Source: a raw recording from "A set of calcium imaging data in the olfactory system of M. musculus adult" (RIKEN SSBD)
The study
The authors image GCaMP calcium signals in vivo by two-photon microscopy at several stages of the adult mouse olfactory system, comparing activity during nasal airflow and during odors at several dilutions.

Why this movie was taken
It is one trial of a series; here the stimulus is an increase in nasal airflow (rates unknown), while a sister trial uses amyl acetate. The tissue is olfactory bulb glomeruli, with the signal probably from mitral/tufted cell dendrites (inferred); GCaMP variant and genotype are not given. Artificial sniffing, one cycle per 0.6 s (inferred). Stimulus times are not recorded; onset near 43 s is inferred from other trials of the series. Both panels show the same 509 x 24 µm strip (0.66 µm per pixel, enlarged 3x). Top: gray fluorescence, lightly smoothed. Bottom: dF/F against the mean of 36-41 s, 4 µm blur: black no change, red +30%, yellow +80%, white +150% or more, blue -25%, cyan -50%. 264 frames, 0.106 s apart, each the mean of 3 scans, cover 36.0-63.9 s of a 70 s recording. No motion or bleaching correction, so tissue shifts can mimic signal changes. The trial was not chosen for its content and may be uneventful.

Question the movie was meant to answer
Does glomerular calcium change when nasal airflow increases, and if so where, when and in which direction?

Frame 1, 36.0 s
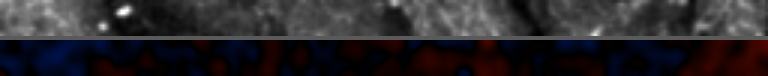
The olfactory bulb glomeruli here are the first relay for smell. In each one, axons of sensory neurons sharing a single receptor type release glutamate onto mitral and tufted cell dendrites, while periglomerular and short-axon cells adjust the gain through inhibition. GCaMP, probably in mitral/tufted dendrites, brightens as calcium enters during synaptic drive and spiking. In other work, many olfactory sensory neurons also respond to mechanical force, so airflow alone can pace glomeruli, and inhibition can push some below baseline. This trial asks whether stronger airflow, probably from about 43 s, excites or suppresses particular glomeruli.

The strip crosses several glomeruli, seen as patches of finely mottled neuropil separated by dim gaps that are probably vessels or poorly labelled periglomerular tissue. Two compact, very bright spots beside one dim gap could be strongly labelled cell bodies or processes cut across.

The network is at baseline under regular artificial sniffing. The glomerulus at one end and a central one sit slightly above their resting mean, while the one at the opposite end sits slightly below. These weak, opposed deviations could reflect different sniff phases, spontaneous activity, noise or small tissue shifts; one frame cannot separate them. No strong response is present.

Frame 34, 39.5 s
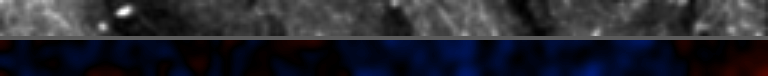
The glomeruli are at rest but not silent: three of them pulse with every artificial sniff. Calcium in the glomerulus beside the two bright spots swings about 6% either side of its mean every 0.6 s, so its repeated dips are the troughs of a rhythm. The far-end glomerulus's neighbour swings about 3% and leads it slightly. The far-end glomerulus also swings about 3%, but nearly half a cycle out of step, as at its peak of about 7% near 39.0 s.

Ordinary sniffs therefore already drive these glomeruli, probably through mechanosensitive or spontaneously active receptor neurons. In anesthetized mice without odor, most tufted cells lock to sniffs, while fewer mitral cells do, with more scattered timing (PMC7378796). The far-end glomerulus's opposite phase could come from later input or inhibition early in the sniff. The dim tissue barely pulses and sideways shifts are tiny, so movement is an unlikely source.

The central glomerulus hardly follows the sniff; it drifts from about 9% above its mean near 36.2 s to slightly below by 37-38 s, probably spontaneous activity.

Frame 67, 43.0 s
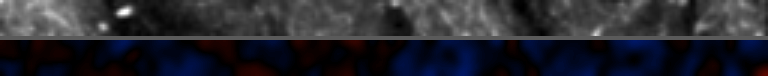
The glomeruli keep their resting sniff rhythm unchanged up to the expected airflow change. The glomerulus beside the two bright spots swings from about 9% below its mean at 40.8 s to 9-11% above at 41.1 and 41.6 s, and is crossing its mean at 43.0 s. The far-end glomerulus's neighbour pulses just ahead of it, and the far-end glomerulus about half a cycle out of step, a little below its mean between peaks. Each glomerulus keeps its phase, as expected if every inhalation delivers a small receptor volley with a fixed local delay.

The dimmer glomerulus between the bright spots and the central one rises about 6% at 42.4 s, stays near 3% for half a second, and is close to its mean by 43.0 s. So brief an event in one glomerulus is probably spontaneous input rather than an early airflow response. The central glomerulus sits 2-4% low with little rhythm. No pulse exceeds the resting range, so if flow increases near 43 s, its effect is not yet visible.

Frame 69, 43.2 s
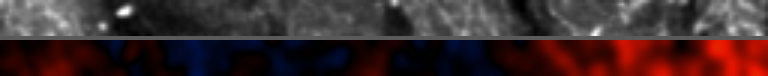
The first strong activation of the trial begins in two glomeruli: the far-end one and its neighbour across the dim gap. Averaged over each glomerulus, GCaMP signal jumps by 43.2 s to about 23% above its mean at the far end and 14% in the neighbour, with hottest parts at 20-30%. The calcium spreads through much of their neuropil, as expected if converging sensory axons release glutamate almost together and drive the mitral/tufted dendrites. The timing fits increased airflow, perhaps sensed by mechanosensitive receptor neurons, although an odor trace carried in the air could do the same.

Both jumps far exceed the resting sniff pulses of about 3%, so they are not a normal within-sniff peak. The far-end glomerulus's faint rise at 43.1 s, by contrast, comes where its resting pulse should peak. The central glomeruli stay near or slightly below baseline, so the drive is selective. The glomerulus beside the bright spots goes from about 5% below its mean to 5% above, slightly ahead of its usual rise. Tissue outlines stay in place, which argues against sideways movement.

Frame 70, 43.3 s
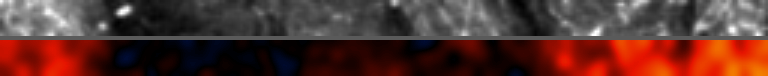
A third glomerulus, the one beside the two bright spots, has now clearly joined the response, so calcium is rising at both ends of the strip. It goes from about 5% above its mean to 23% within one frame, so the weak signal at 43.2 s was probably its onset. The far-end pair keeps climbing, the far-end glomerulus to about 42% and its neighbour to about 26%, as expected while receptor axons keep releasing glutamate and calcium accumulates in mitral/tufted dendrites.

The third glomerulus trails by about 0.1 s. It trailed the far-end glomerulus's neighbour by nearly as much during resting sniffs, so the delay is probably a standing property, such as receptor sensitivity, airflow arrival or local inhibition. The far-end glomerulus is different: its resting pulse should be falling now, so stronger flow seems to recruit it at a new, earlier phase. The central glomerulus and the dimmer one beside it have risen to about 4% above their means, perhaps the start of their own responses, though scattered light is possible. Steady outlines and unchanged bright spots argue against tissue movement.

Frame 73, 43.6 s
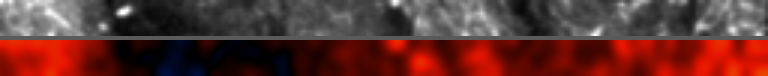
The active glomeruli have passed their first peak while the central one is still filling with calcium, so the response is staggered rather than synchronous. The far-end pair tops out near 43.4 s, at about 48% in the far-end glomerulus and 30% in its neighbour, and falls to about 29% and 17% by 43.6 s. The glomerulus beside the two bright spots peaks near 37% at 43.5 s and is at 27% by 43.6 s. Both peaks fall where the resting sniff pulses of the neighbour and of this glomerulus would have peaked, so stronger flow probably enlarges the same inhalation-locked volley.

The central glomerulus climbs steadily to about 20%, more in its hottest patches. The dimmer glomerulus beside it responds too, reaching about 10% at 43.5 s, so five glomeruli are now active. The early fall probably reflects receptor input waning after one inhalation, helped by periglomerular and presynaptic inhibition. Weaker drive or delayed release from inhibition could make the central glomerulus late; in other work, mitral and tufted cells prefer different sniff phases (PMC7378796). The dimmest tissue beside the bright spots stays near baseline.

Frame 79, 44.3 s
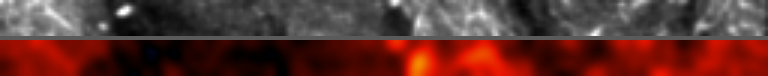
The glomeruli go through a second cycle of activation, paced at the sniff period but in two different phases. In the far-end pair, calcium rebounds by 43.9 s and peaks around 44.0 s, at about 46% in the far-end glomerulus and 33% in its neighbour, roughly 0.6 s after the first peak, then falls to about 21% and 14% by 44.3 s. The glomerulus beside the two bright spots again trails by about a frame, peaking near 35%, and the dimmer glomerulus rises with it to about 10%. The central glomerulus runs nearly opposite: it sags from about 23% to 18% as the others peak, then climbs to about 30% at 44.3 s as they fall.

This repetition fits receptor axons releasing a glutamate volley with each inhalation, and the second peak, about equal to the first, argues against a one-off transient. The central lag of about 0.2-0.3 s makes scattered light from the others unlikely; weaker, later drive or rebound from periglomerular inhibition could explain it. Its hottest spot borders the dim gap, where pulsatile movement may exaggerate it. The dimmest tissue brightens by only a few percent near 44.1-44.2 s, which scattered light could supply, and shows no suppression.

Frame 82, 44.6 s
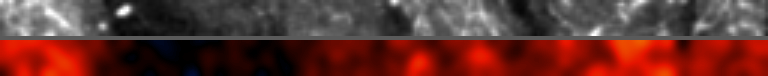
The glomeruli enter a third activation cycle, again in two phases, but the balance among them has shifted. The central glomerulus passes its late peak and loses calcium steadily, from about 30% to 19% by 44.6 s. The glomerulus beside the two bright spots bottoms out at 44.4 s near 14%, then climbs quickly to about 27%, as expected if the next inhalation triggers a fresh glutamate volley. The far-end glomerulus's neighbour climbs from about 14% at 44.3 s to 25% by 44.5-44.6 s, more in patches, which may reflect uneven dendritic input.

The far-end glomerulus makes only a small rise, from about 19% to 22% at 44.5 s, in step with its neighbour. Having been strongest at the outset, it now receives or passes on much less of each volley, probably through receptor adaptation or presynaptic inhibition of its axons. The dimmer glomerulus pulses again to about 10%. The dimmest tissue stays within a few percent of baseline, with patches near the noise that do not establish lateral inhibition.

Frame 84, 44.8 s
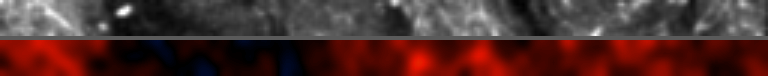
The third activation cycle ends here, weaker than the second in every early-phase glomerulus. The far-end glomerulus's neighbour loses calcium quickly, from about 25% above baseline at 44.6 s to 13% by 44.8 s. The far-end glomerulus falls from its small peak of about 22% at 44.5 s, less than half its second peak, to 8%. The glomerulus beside the two bright spots holds its peak near 27% through 44.7 s and then drops to about 18%, again trailing slightly.

The smaller third peak probably reflects receptor adaptation or presynaptic inhibition limiting glutamate release, although one weak sniff would look the same. The unequal loss, greatest at the far end, favours a difference between receptor populations or local inhibition. Calcium falling this fast suggests the drive stopped abruptly, but axial movement could steepen it. The central glomerulus stays near 18%, and about 25% in its brighter patches, while the others fall, consistent with its later phase, though no new rise is clear. Negative patches in the dimmest tissue change place each frame, so they look like noise rather than lateral inhibition.

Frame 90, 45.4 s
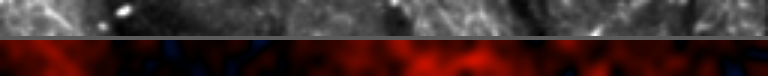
The glomeruli complete a fourth sniff-locked cycle, and those that began strongest have lost the most. The far-end glomerulus's neighbour peaks near 17% at 45.1 s, about two-thirds of its third peak. The far-end glomerulus peaks with it at about 14% before returning almost to baseline by 45.4 s. Two shrinking cycles in a row make a single weak sniff less likely and favour adaptation, probably in receptor neurons or through presynaptic inhibition of their axons.

The glomerulus beside the two bright spots declines less, peaking at about 23% at 45.2 s, again slightly later. The central glomerulus peaks near 22% at 44.9-45.0 s, falls to about 13% just after the others peak, then begins refilling at 45.4 s, so its late phase is stable and fits delayed drive or inhibition released late in each sniff. Its peaks have fallen too, from about 30%, so weakening flow could contribute. But since the second cycle the far-end glomerulus has lost about two-thirds of its peak and the central one only a quarter, so fading must also differ between glomeruli. The dimmest tissue shows only shifting, near-noise patches.

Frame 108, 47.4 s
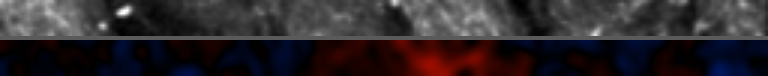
The glomeruli keep following the sniff rhythm, but the sustained calcium under it drains away. The glomerulus beside the two bright spots peaks near 15% at 45.8, 46.5 and 47.0 s, while its troughs fall from about 5% to baseline by 47.4 s. Its swing within each sniff is now about as large as at rest, so the added flow chiefly leaves a raised average. The far-end glomerulus's neighbour fades steadily, peaking at about 14, 11 and 8%. Receptor adaptation or weakening flow could both do this.

The central glomerulus stays out of phase, sagging to about 6% at 47.0 s and refilling to about 10% by 47.4 s as the others empty; its peaks decline from about 20% to 10-12%. The dimmer glomerulus next to it keeps pulsing in phase with the one beside the bright spots, to about 7-9%.

The far-end glomerulus makes shrinking early-phase pulses, from about 7% at 45.7 s to 2% at 46.9 s, with troughs 2-4% below its mean. Those troughs are no deeper than its resting ones, so they show lost drive rather than suppression.

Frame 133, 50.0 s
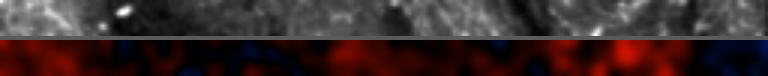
The glomeruli have settled into pulses much like their resting ones, riding on a small raised average. The glomerulus beside the two bright spots peaks at about 10-13% in each sniff and empties to baseline or just below between, as at 49.2 s; its swing matches rest, while its average sits only about 5% up. The far-end glomerulus's neighbour pulses to about 5-7%, then makes one larger volley of about 12% at 50.0 s. One cycle is not a trend and may reflect sniff-to-sniff variation in receptor drive or inhibition.

The central glomerulus keeps firing late, unlike at rest, to about 10-13% until 49.3 s, and is near 3% at 50.0 s as the others peak. Stronger flow seems to have added an input to it that ordinary sniffs barely provide.

The far-end glomerulus averages 2-3% below its mean, with small pulses still in its neighbour's phase. Its troughs are scarcely deeper than at rest, so weak inhibition, bleaching or axial drift could each explain so small a deficit. The dimmer glomerulus stays about 4% up.

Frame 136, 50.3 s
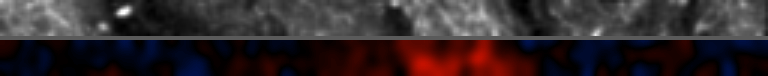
The glomeruli hand activity over within half a sniff: the early-phase pair empties, then the central one fires its late volley. The far-end glomerulus's neighbour falls from about 12% at 50.0 s to baseline by 50.3 s, while the glomerulus beside the two bright spots holds near 10% until 50.1 s and then drains, still trailing slightly. The central glomerulus stays near 3-5% until 50.2 s, then jumps to about 15% in one frame across most of its neuropil.

So abrupt a rise suggests many mitral/tufted dendrites being driven together, through late receptor input or release from periglomerular inhibition. Its peak is about half that of its second cycle, so it has faded too, but far less than the far-end glomerulus.

The far-end glomerulus dips about 5% below its mean at 50.1-50.2 s, then returns close to it by 50.3 s. Its troughs at rest reached nearly that depth, so the dip is probably an ordinary part of its sniff rhythm rather than new suppression.

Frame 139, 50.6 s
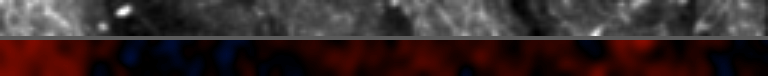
The glomeruli hand activity back to the early-phase pair as the next sniff begins, about 0.6 s after the last volley. The far-end glomerulus's neighbour refills first, rising from 50.4 s to about 8% at 50.5 s. The glomerulus beside the two bright spots follows about one frame later, from near baseline at 50.3-50.4 s to an even 12% by 50.6 s. This lag was present at rest and at onset, which suggests a stable difference in receptor sensitivity, airflow arrival or local inhibition.

The central glomerulus drains over the same interval, from about 15% to 5%, more gradually than it rose, as expected if its drive ends and calcium is cleared while GCaMP unbinds it.

The neighbour stays below its 50.0 s peak, so that larger cycle looks like sniff-to-sniff variation. The far-end glomerulus rises from about 5% below its mean to 2% above at 50.5 s, a small volley in step with its neighbour and not in its resting phase. The raised flow therefore probably still reaches it at the early phase, though weakly. Negative patches in the dimmest tissue still shift between frames and remain unconvincing as suppression.

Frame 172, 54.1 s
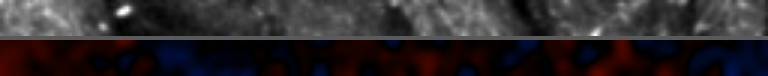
The glomeruli drift back toward their resting averages while the sniff rhythm continues. The glomerulus beside the two bright spots still swings about 6% each way, as at rest, with peaks of 6-10% and troughs 4-6% below its mean; only its average has fallen, from about 5% to 2% up. At 54.1 s it is on the rising side of a pulse. The far-end glomerulus's neighbour has returned to its resting swing of about 3%, with peaks of 2-6%. Little of the added excitation is left, whether because receptors have adapted or because flow has weakened.

The central glomerulus keeps its late phase, with irregular peaks of about 7-9% until 53.5 s and smaller ones after, so some of the extra drive persists there. The dimmer glomerulus beside it still averages about 2% up.

The far-end glomerulus averages about 3% below its mean, with weak pulses still in its neighbour's phase. So small a deficit could be mild inhibition after strong drive, but bleaching or local axial drift would suffice. The dimmest tissue stays within about 1-2% of baseline.

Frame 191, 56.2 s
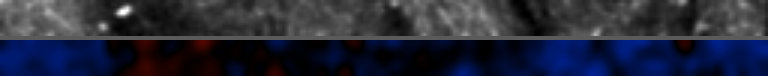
Calcium sinks below rest in the glomeruli that had been excited, while the sniff rhythm continues on the falling average. The glomerulus beside the two bright spots peaks at about 8% and 7% at 54.2 and 54.9 s, but then only at about 1% and 5% below its mean at 55.5 and 55.9 s, and reaches about 9% below at 56.2 s. The far-end glomerulus's neighbour makes a last rise above its mean at 54.8 s and falls to about 8% low, and the far-end glomerulus to about the same.

The central glomerulus fires one more late volley, about 12% at 55.2 s and nearer 20% in its hottest part, then drops below its mean by 55.7 s without another.

This covers several sniffs, so it is not a trough. Airflow probably fell back, withdrawing receptor drive, with lingering inhibition or adapted receptors causing the undershoot. A sister odor trial on the same strip loses its central response at nearly the same time, from about 55.4 s, which favours a scheduled end of the stimulus over chance movement. Bleaching should be slower than this.

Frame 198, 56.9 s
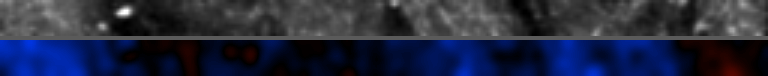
The glomeruli stay below rest for a full cycle, but their sniff rhythm survives. The glomerulus beside the two bright spots moves from about 14% below its mean at 56.4 s to 9% below at 56.6-56.7 s and 16% below at 56.9 s, a smaller version of its usual pulse. The far-end glomerulus's neighbour sits about 7-10% low, and the central one sinks from about 3% to 9% low with no late volley. Small receptor volleys therefore still arrive while the average excitation has fallen, probably through withdrawn drive plus adapted receptors or lingering inhibition, though axial drift remains possible.

The far-end glomerulus rises from about 8% below its mean to 3% above at 56.9 s, across much of its neuropil. This comes just as the glomerulus beside the bright spots reaches its trough, which is the opposite phase the far-end one had at rest. It may be returning to its resting rhythm now that early-phase drive is weaker, although one cycle cannot prove it.

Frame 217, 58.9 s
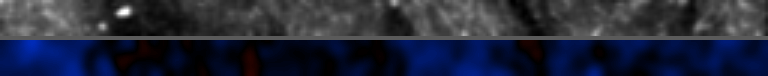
Calcium stays below rest, yet every sniff still moves it. The glomerulus beside the two bright spots averages about 12% low and swings about 3% each way, half its resting pulse, between roughly 8-11% and 15-16% below its mean. The far-end glomerulus's neighbour averages about 7% low with a pulse of about 1.5%, also halved; its higher value of about 5% below at 58.9 s is a pulse peak, not recovery. The central glomerulus stays about 4-9% low without a clear pulse.

The far-end glomerulus is nearly spared. It averages only about 2% low, pulses about 2% each way much as at rest, and again peaks while the glomerulus beside the bright spots is near its trough, at 57.0, 57.6 and 58.3 s. Its rise at 56.9 s was thus the start of a repeating rhythm.

Halved pulses on a lowered average suggest weaker receptor input or adapted receptors in the early-phase glomeruli, and inhibition lingering for seconds is possible. An undershoot this long is hard to explain by afterhyperpolarization alone. Axial drift may contribute, because some of the deepest deficits lie on small bright structures.

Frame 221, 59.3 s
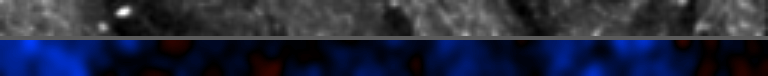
The glomeruli swing through half a sniff in opposite directions, which is their surviving rhythm rather than a new change of state. The glomerulus beside the two bright spots goes from about 10% below its mean at 59.0 s to 15% below at 59.3 s, and the far-end glomerulus's neighbour from about 5% to 9% below, each from the top to the bottom of its small pulse. The far-end glomerulus climbs from about 6% below to its mean over the same time. The central glomerulus stays about 5-8% low.

This repeats the opposition seen at 56.9 s four sniffs earlier and in the cycles between, so inhalation still delivers input with two timings. In the early-phase glomeruli it probably brings weak receptor volleys. At the far end it could bring later input, or release from inhibition that acts early in the sniff. Opposite directions rule out bleaching as the cause of the rhythm, and one shared tissue movement would be unlikely to keep the same phases as at rest.

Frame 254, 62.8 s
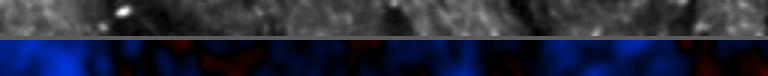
The glomeruli hold a low, steady state with a weak sniff rhythm, and three of them show no recovery nearly seven seconds after calcium fell below rest. The glomerulus beside the two bright spots averages about 13% below its mean and still pulses about 3% each way every 0.6 s. The far-end glomerulus's neighbour averages about 7% low with a smaller pulse, and the central one about 8% low with almost none.

The far-end glomerulus averages about 2% low and pulses about 2% each way, peaking near its mean when the glomerulus beside the bright spots is lowest. The persistence of both phases over several sniffs shows that receptor input continues, so the low state is reduced drive or raised inhibition, not silence.

Such persistence fits adapted receptors, a lasting loss of tonic drive or prolonged inhibition better than afterhyperpolarization. Slow axial drift is also possible, because the neighbour's deepest deficit stays on one small bright structure. Uniform bleaching does not explain it: the dimmer glomerulus is only about 1% low, and the decline does not deepen.

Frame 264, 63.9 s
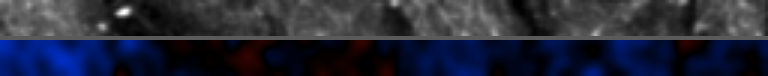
The glomeruli end the record still pulsing weakly with each sniff and with calcium below rest in three of them. The glomerulus beside the two bright spots moves between about 11% and 18% low and ends near 13%. The far-end glomerulus's neighbour eases to about 3% low at a pulse peak and ends near 5%. The far-end glomerulus keeps its opposite phase, with a peak just above its mean at 63.1 s, and ends slightly low.

The central glomerulus briefly rises from about 8% below its mean almost to it at 63.0 s, mainly along the side facing the far-end glomerulus's neighbour, then settles near 5% low. So local a signal could be a spontaneous burst in a few dendrites or slight movement at the border.

Overall, the movie supports resting sniff-locked activity, a selective, phase-staggered excitation from about 43.2 s that fades unevenly, and a lasting deficit after about 55.5 s on which the rhythm continues at reduced size. Withdrawn drive with adapted receptors or persistent inhibition probably explains the low state. Axial drift remains possible, so sustained suppression is not established.

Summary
Each olfactory bulb glomerulus pools sensory axons that share one receptor type. Their glutamate drives mitral/tufted dendrites, probably the GCaMP source here, while periglomerular and short-axon cells restrain both sides. Three glomeruli already pulsed with every 0.6 s sniff at rest: about 6% each way beside the two bright spots, and about 3% in the far-end glomerulus and its neighbour, the far-end one nearly half a cycle out of step. From 43.2 s the far-end glomerulus and its neighbour brightened strongly, followed about 0.1 s later by the one beside the bright spots, while the central one filled last and a dimmer glomerulus next to it rose about 10%. Whole-glomerulus peaks reached about 48%, 30%, 37% and 30% in the four stronger ones over the first two sniffs. The far-end glomerulus faded within about three seconds. Elsewhere the sniff pulses shrank back to about resting size by 48-55 s, riding on a small, decaying rise, while the central glomerulus kept late volleys until 55.2 s. After about 55.5 s calcium fell below rest, by about 13% beside the bright spots and 7% in the central glomerulus and the far-end one's neighbour, lasting to 63.9 s. The pulses continued, at about half size in the early-phase glomeruli, and the far-end one stayed near its mean in its resting phase. Reduced receptor drive, with adaptation or inhibition, probably explains this.

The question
The movie answers largely, if flow did rise near 43 s. Glomerular calcium clearly rises: 43.2-43.6 s show selective, staggered excitation in five glomeruli, while the dimmest tissue stays near baseline. The rise far exceeds the resting sniff pulse seen before 43.0 s, repeats with each sniff through 45.4 s, and then mostly fades. In the sister trial with amyl acetate on the same strip, the glomerulus beside the bright spots falls at onset and the central one rises about twice as much, so the airflow pattern is distinct. The later decrease (55.5-63.9 s) is also visible. It follows the sister trial's schedule closely and recurs there in the same three glomeruli, which share similar starting brightness in both trials, so permanent bleaching is an unlikely main cause. Drift in depth is not excluded. Without recorded stimulus times or flow rates, one trial cannot prove that airflow, rather than an odor trace in the air, caused the rise, nor separate real suppression from lost drive.

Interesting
1. The central glomerulus hardly follows resting sniffs, but under stronger flow it fires about 0.2-0.4 s after the early-phase ones. Late receptor input or release from periglomerular inhibition could set this phase. I am fairly sure of the lag, not its cause. Imaging receptor axons and mitral/tufted dendrites together, with and without GABA blockers, would separate them.

2. The far-end glomerulus changes phase. It pulses late at rest, fires early with its neighbours during the response, fades fastest, and pulses near its resting phase again after 56.9 s. Flow may recruit an early input that adapts quickly, uncovering later input or inhibition. I am confident of the phase change, less so of its cause. Stepping the flow rate while imaging axons, and GABA-B block, would test it.

3. The below-rest state lasts about eight seconds in three glomeruli, with sniff pulses about halved in the two that had clear ones at rest. It could reflect adapted receptors, lost tonic drive or persistent inhibition; my confidence in the cause is low. After prolonged odor, glomerular habituation was traced mainly to the receptor neurons (PMC4585128), and the same may hold for flow. A calcium-insensitive reference label, volume imaging and recorded airflow would test it, as would stopping airflow at varied times.

